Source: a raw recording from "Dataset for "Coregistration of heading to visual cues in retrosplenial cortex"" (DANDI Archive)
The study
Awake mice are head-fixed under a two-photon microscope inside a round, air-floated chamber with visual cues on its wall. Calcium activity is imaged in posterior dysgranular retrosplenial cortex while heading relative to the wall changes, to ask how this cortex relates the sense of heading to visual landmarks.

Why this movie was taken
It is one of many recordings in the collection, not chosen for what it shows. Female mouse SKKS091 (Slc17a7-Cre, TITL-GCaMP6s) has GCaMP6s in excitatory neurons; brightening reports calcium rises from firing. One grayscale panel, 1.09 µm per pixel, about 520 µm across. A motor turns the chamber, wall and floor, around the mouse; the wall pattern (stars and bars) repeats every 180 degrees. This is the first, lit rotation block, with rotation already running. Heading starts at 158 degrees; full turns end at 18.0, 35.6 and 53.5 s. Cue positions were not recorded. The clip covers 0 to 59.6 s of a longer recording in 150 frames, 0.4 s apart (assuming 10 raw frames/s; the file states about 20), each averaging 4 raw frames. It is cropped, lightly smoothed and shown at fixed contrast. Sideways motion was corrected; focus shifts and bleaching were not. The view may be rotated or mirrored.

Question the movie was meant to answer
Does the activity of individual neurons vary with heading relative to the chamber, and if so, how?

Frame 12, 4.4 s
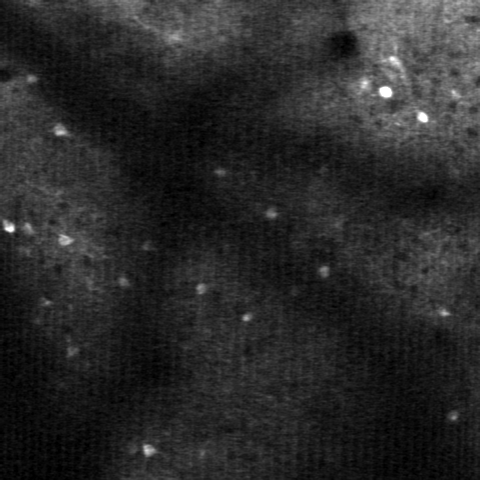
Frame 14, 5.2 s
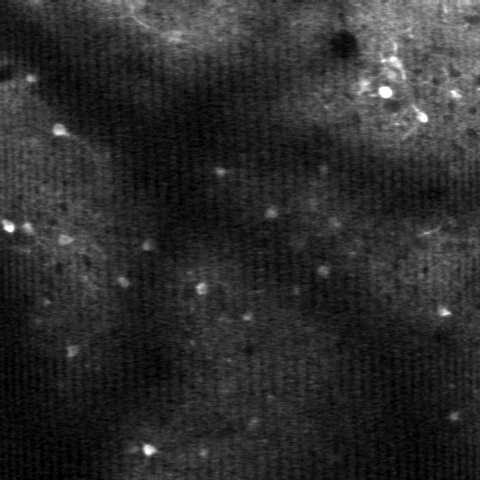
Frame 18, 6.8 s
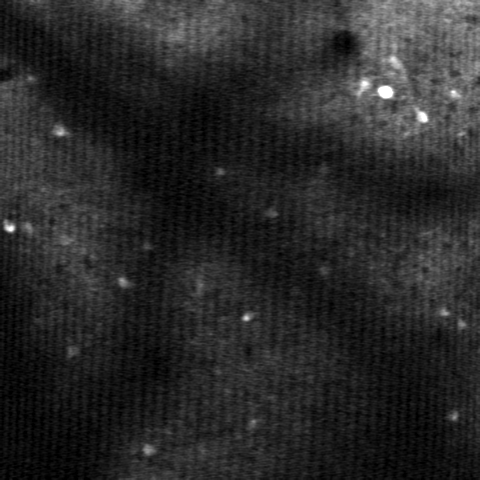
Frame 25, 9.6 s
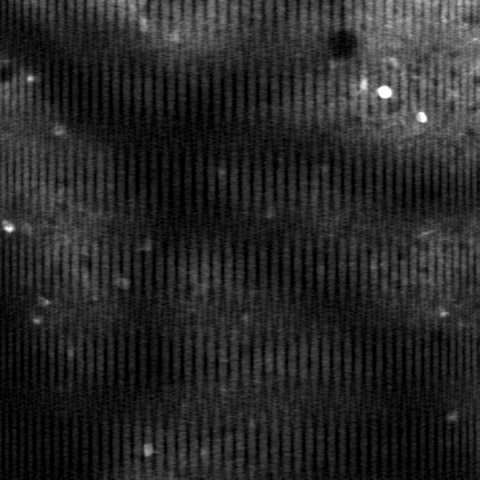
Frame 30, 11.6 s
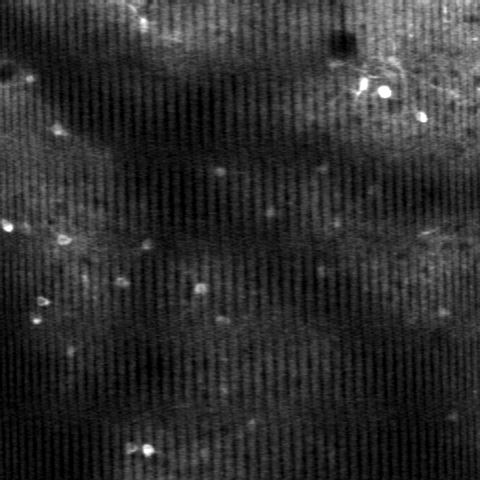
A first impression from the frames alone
A neglected neuron is bright at about the same chamber angle on all four passes. This soma is prominent near 4.8 to 6.8 s, 23.6 to 25.2 s, 39.6 to 42.0 s and again at 59.6 s. It is mostly weak near 13 to 20 s, 27 to 37 s and 49 to 57 s. These bright periods fall about 0.2 to 0.4 of the way through each turn, closer to a once-per-turn response than the cells stressed in the summary. Near 24 s it brightens while much of the field dims and nearby processes are soft, so focus alone does not easily explain that pass. Caveats: it remains visible at 8.4 s, a close neighbour may be confused with it at 42 to 47 s, and focus is good on some of the other passes.

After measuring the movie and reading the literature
One neuron's brightest moments share a chamber direction
In a one-minute movie, one neuron in a mouse's navigation cortex was brightest near the same chamber direction on three full turns and part of a fourth, but this did not repeat in a second movie of the same field and may be chance.

The main tests do not secure this finding. The same neuron was not reliably tuned in the one other movie of its field (0 of 1; r -0.15 to -0.18, p 0.77-0.84). Regressing out neighbours and focus together leaves turn-to-turn reliability at p 0.075-0.087, and most deconvolved versions are not significant. Darkness and later rotation blocks, needed to name a cell class, are not in the clips.

What is seen is narrower. One neuron, separable from four close neighbours, has its largest brightening at headings 269, 282 and 229 on three of three full turns, and at 281 on a fourth pass that covers only a third of a turn and ends during the event. The three full-turn maxima fall within 53 degrees (p 0.064; p 0.0125 with the partial pass). Raw turn-to-turn correlation is 0.44-0.57, p 0.004-0.05 depending on where turns are cut. The cell was chosen by eye and its p of 0.043 would not survive correction for the 87 spots screened.

The reader missed a smaller transient of the same soma at headings 118, 76 and 104, in three of three full turns, 0.64-0.72 of the turn's maximum. A post hoc test gives p 0.028. It lies roughly opposite the main lobe, and the wall repeats every half turn, so a two-lobed response is possible. In turn 1 it barely stands out, and a neighbour rises with it at 16 s. Linking it to landmarks is inference. Some brightness suspected at 42-48 s belongs to three neighbours.

Focus, time and background account for 37% of the variance, and the four neighbours for 11%. Focus alone leaves some repetition (p 0.006-0.066), although turn 3's maximum then shifts to 105 degrees at two of three cuts. A single imaging plane cannot exclude depth changes; averaging and smoothing cannot by themselves create heading-locked timing; the short excerpt makes chance alignment credible. In the second movie the cell was dim, perhaps at another depth, so that failure counts against the claim without refuting it.

I put real heading modulation at about 0.5, chance at about 0.35, and the rest on focus and neighbours. The source paper, PMC10082791, already describes one- and two-lobed retrosplenial neurons under the same symmetric cues, and a rat study reports twofold tuning with unequal peaks (PMC9761682). Nothing is left as new; this is at most a weak single example of a published response type.

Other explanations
1. Chance timing of spontaneous transients in an active, declining cell, chosen by eye (0.35). For: nine peaks in 60 s; three-turn arc p 0.064; no repeat; p 0.043 is not exceptional among 87 spots. Against: raw reliability p down to 0.004 at some turn cuts.
2. Focus shifts as main cause (0.1; likely a contributor). For: 37% of variance explained with time and background; the early-minus-late image index correlates 0.44 with A; true z was not recorded. Against: A correlates weakly or negatively with neighbours (B -0.24, C 0.00, D -0.30, E 0.20), and the residual still repeats at p 0.006-0.066 before neighbours are removed.
3. Neighbour signal or shared events (0.05 as main cause). For: E rises together with A at 16.0 s, and C is active at 59.2 s; removing neighbours lowers r to 0.15-0.33. Against: B-E explain only 11% of A; the 24.0, 31.6 and 39.2 s events have no matching neighbour event. Some of the loss may be over-correction.
4. Shared arousal (not excluded, small). A correlates 0.34 with the population mean; after depth and population removal r is 0.26-0.47, p 0.006-0.086.
5. A clean once-per-turn heading cell (the reader's reading): about 0.2, a share of the 0.5 above. For: the main lobe is larger in 3 of 3 full turns. Against: the smaller event in 3 of 3.

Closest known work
Nearest: PMC10082791 (opened), same preparation, symmetric cues, one- and two-lobed retrosplenial neurons. What differs here is one undeconvolved neuron over 3.34 turns; nothing is left as new.
PMC9761682 (passages opened): rat retrosplenial cells with twofold tuning in twofold-symmetric rooms, sometimes with unequal peaks; electrodes, free movement.
PMC6055052 (passages opened): model of bidirectional retrosplenial cells, with an account of Jacob 2017; no imaging.
PMC10932540 (passages opened): 12% of mouse retrosplenial cells meet an HD criterion; tetrodes, single prominent cue.
PMC7318612 (abstract only): z-motion artefacts in behaving mice.

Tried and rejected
Corrections to my first report: the secondary ratio 0.61-0.82 was wrong (0.64-0.72); neighbour distances were 11-35 px, not 15-35; 'four of four passes' overstated a fourth pass that covers a third of a turn; probability lowered from 0.6 to 0.5.
Single-cell reading of 42-48 s brightness: rejected. Saturation: rejected. Depth alone and population drive alone: insufficient, but neighbours plus depth remove significance. Same-field confirmation: failed. Deconvolution: mostly not significant. A check mosaic used wrong crop rows; a check was a syntax error. Light-off, odd/even turns over the whole recording and true z: cannot be run on the clips.
Could processing have made it? One optical plane with rigid X-Y shifts leaves depth changes in. Averaging 4 frames and 0.7 px smoothing can mix adjacent somata but cannot create heading-locked timing. Contrast is fixed, so there is no per-frame rescaling. The excerpt matters most: only 3.34 turns, ending during the last event. The 10 versus 20 Hz ambiguity affects decay times and deconvolution; the headings were taken as paired to frames in the supplied record.

